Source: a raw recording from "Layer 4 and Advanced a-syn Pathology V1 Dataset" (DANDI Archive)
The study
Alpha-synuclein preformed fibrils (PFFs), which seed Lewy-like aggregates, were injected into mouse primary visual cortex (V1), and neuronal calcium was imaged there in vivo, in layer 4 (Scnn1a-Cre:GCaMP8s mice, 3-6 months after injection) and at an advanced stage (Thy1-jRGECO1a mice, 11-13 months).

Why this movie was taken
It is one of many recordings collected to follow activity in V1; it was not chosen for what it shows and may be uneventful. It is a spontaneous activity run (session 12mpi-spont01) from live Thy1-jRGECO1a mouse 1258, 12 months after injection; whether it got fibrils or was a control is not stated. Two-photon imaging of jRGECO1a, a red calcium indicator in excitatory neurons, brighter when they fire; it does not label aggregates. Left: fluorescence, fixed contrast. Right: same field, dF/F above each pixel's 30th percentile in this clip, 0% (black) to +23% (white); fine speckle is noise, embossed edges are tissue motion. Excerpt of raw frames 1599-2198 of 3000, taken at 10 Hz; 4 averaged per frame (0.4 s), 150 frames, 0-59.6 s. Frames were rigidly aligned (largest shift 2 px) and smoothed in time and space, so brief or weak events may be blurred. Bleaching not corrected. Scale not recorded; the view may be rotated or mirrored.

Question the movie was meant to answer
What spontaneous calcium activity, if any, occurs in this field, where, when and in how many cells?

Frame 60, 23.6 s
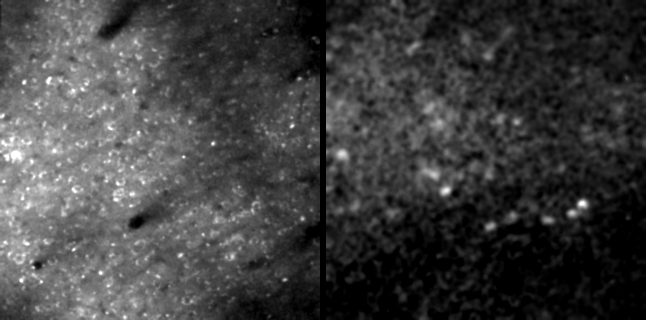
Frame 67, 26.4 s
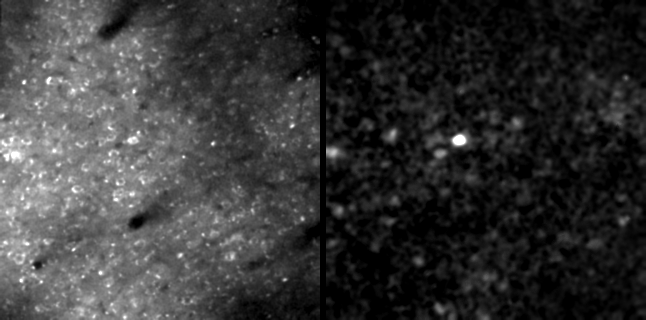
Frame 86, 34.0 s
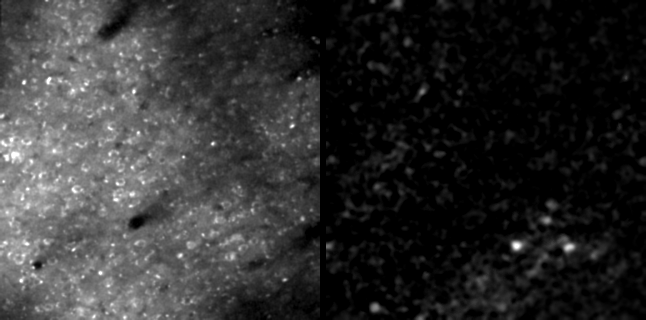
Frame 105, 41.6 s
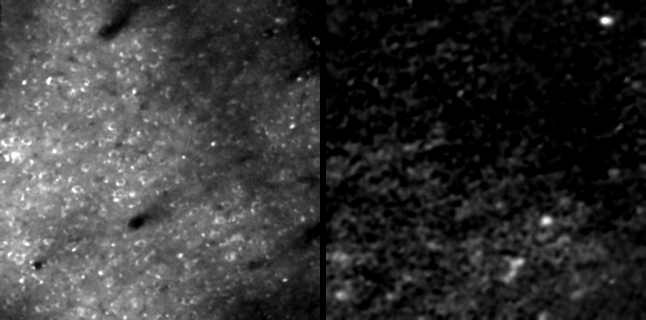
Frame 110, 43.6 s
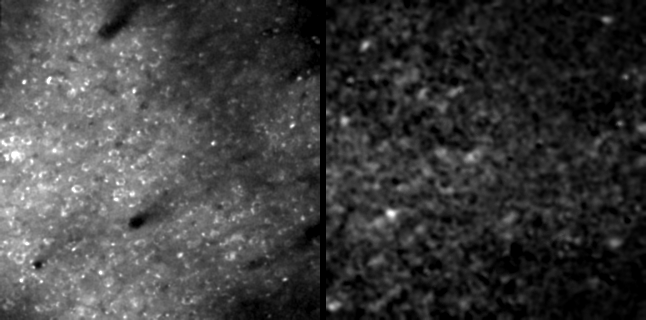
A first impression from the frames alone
The regional mesh swings end along a border that keeps nearly the same direction, close to the image rows. Seen: the mesh divides into a raised part and a dark part at 1.6, 20.4, 23.6, 25.2, 48.0, 50.8 and 57.2-57.6 s. The border usually runs almost along the image rows, slightly tilted at 23.6 s, and either side can be the raised one. Inference: it could be a fixed functional or depth-related border, or a slow wave with a preferred axis, in dendrites and axons. A point the notes did not test: a raster scan reads rows in sequence, so a brightness change shorter than one raw frame, a detector or laser fluctuation, or tissue motion during the scan would also make row-parallel bands. Until that is settled, the regional-input explanation is weaker than the notes imply.

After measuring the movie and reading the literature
Half-field brightness swings unlike a scan fault
In this mouse's visual cortex the background between cells often brightens on one side of a nearly horizontal line; in 15 of 17 such episodes bright cells did not brighten in step, which speaks against a simple microscope fault and fits regional nerve-fibre activity, although its cause was not tested.

The first reader saw the background of this V1 field brighten on one side of a nearly horizontal line, and warned that a raster scan could do this. The pattern is there: 17 episodes, either side raised, with 84% of gradient variance vertical and an axis 9 deg from vertical. The line moves between about rows 130 and 245 and tilts opposite ways at frames 60 and 146, so a fixed border does not fit.

What speaks against my reading comes first. I had relied on cell events occurring where the background was raised (z 5.9). Measured more than 60 px from the cell, the effect falls to z 2.6, with 60 of 111 cells and 74 of 150 onsets positive; it appears in only 1 of 4 other movies. Light from active cells may have lifted their own surround. Cell onsets also do not follow the two apparent sweeps. In 2 of 17 episodes bright structures scaled with the background, and in 4 dark ones did not. Every movie leans to vertical gradients, for which I have no explanation.

What remains is the scaling test. A laser or detector gain change, or blood above the field, would scale bright cells with their surroundings; an added offset would leave dark gaps and vessels as contrasted as before. Between raised and lowered sides, bright structures followed 0.03 of the band change (below half in 15 of 17 episodes) and dark ones 0.91 (above half in 13 of 17). The same band injected as gain gave 0.76 for bright structures. Light from fine processes that leaves the bright bodies unchanged fits this. In four other movies the bright half repeats in 49 of 51 episodes, the dark half in only 27 of 51. Row displacement is unrelated to the bands, and apparently the same tissue has another axis during gratings.

Could processing have made it? Rigid alignment, four-frame averaging and smoothing cannot create opposite-sided swings alone, but they lengthen brief ones and could turn an aliased fast rhythm into slow bands. The 30th-percentile baseline affects only the right panel; I measured the left. Its fixed contrast clips about 0.1% of pixels at the top, and my injected control was added after clipping, so it does not test that. The 60 s excerpt limits the count. Raw 10 Hz rows or a rotated scan would decide and are not available.

Coherent V1 neuropil is known (PMC5519560); no source paper was found. Seen: row-near swings that do not behave like gain. Inferred: neuropil activity. Untested: its drive, and any link to fibrils, since the group is unknown.

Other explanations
1. Laser, detector or line-rate fluctuation: about 5%. For: borders near rows, vertical lean in all movies. Against: 15 of 17 episodes, opposite tilts, several-frame persistence. Decisive test (raw 10 Hz rows, rotated scan) not possible.
2. Heartbeat near 10 Hz aliased into rolling bands: about 4%. For: could roll either way. Against: no row displacement, no repeating train, bright structures unchanged. Raw frames needed.
3. Tissue motion, focus or tilt: about 10%. For: frames 12-13 scale like this and lie in an interval of low local contrast; the dark test fails in rec_16238531. Against: frames 45-49, probably focus or motion, give bright slope +0.105, unlike the strong bands.
4. Blood absorption above the field: about 4%. It should scale cells and background alike.
5. Fixed functional or depth border: about 5%. Border moves between about rows 130 and 245.
6. Slow travelling wave, a version of the main explanation: about 10%. 2 sweeps of 17 episodes, opposite directions; cell onsets do not follow (rho +0.51, n 20, against the sweep; -0.10, n 12).

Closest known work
Nearest, opened: PMC5519560 (passages read): two-photon V1 neuropil; patches correlate about 0.67 in quiet wakefulness, falling gently with distance to 200 um. Same: coherent V1 background whose correlation falls with distance. Differs: smaller fields, noise correlations during gratings; no half-field borders in passages read. What is left: only the description of half-field swings along a preferred axis in one clip.
Also opened in passages: PMC11782206, slow huge calcium wave after cortical impact, with later depression; PMC5550430, drug-induced V1 seizures as standing waves, far larger; PMC8632658, abstract says cortical activity propagates as waves, barrel cortex; PMC8643497, alpha-synuclein striatal seeding, neuropil removed as contamination.

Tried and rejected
- Lag maps: y lag 2.3-2.8 s over the field, r2 only 0.24 and 0.56; no lag at 14-22 s.
- All-band contrast slope 0.44-0.51, ambiguous; split into bright and dark.
- Near-surround cell coupling (z 5.9 here, 2.8-7.7 in 4 others) no longer used as strong evidence: with far background z 2.6 here and -0.1, 2.8, 1.0, 0.5 in the others.
- Pixel-level field matching weak; one script failed, redone.
- Whole-clip top-bottom lag uninformative.
- Not possible: raw 10 Hz rows, rotated scan, all 3000 frames.

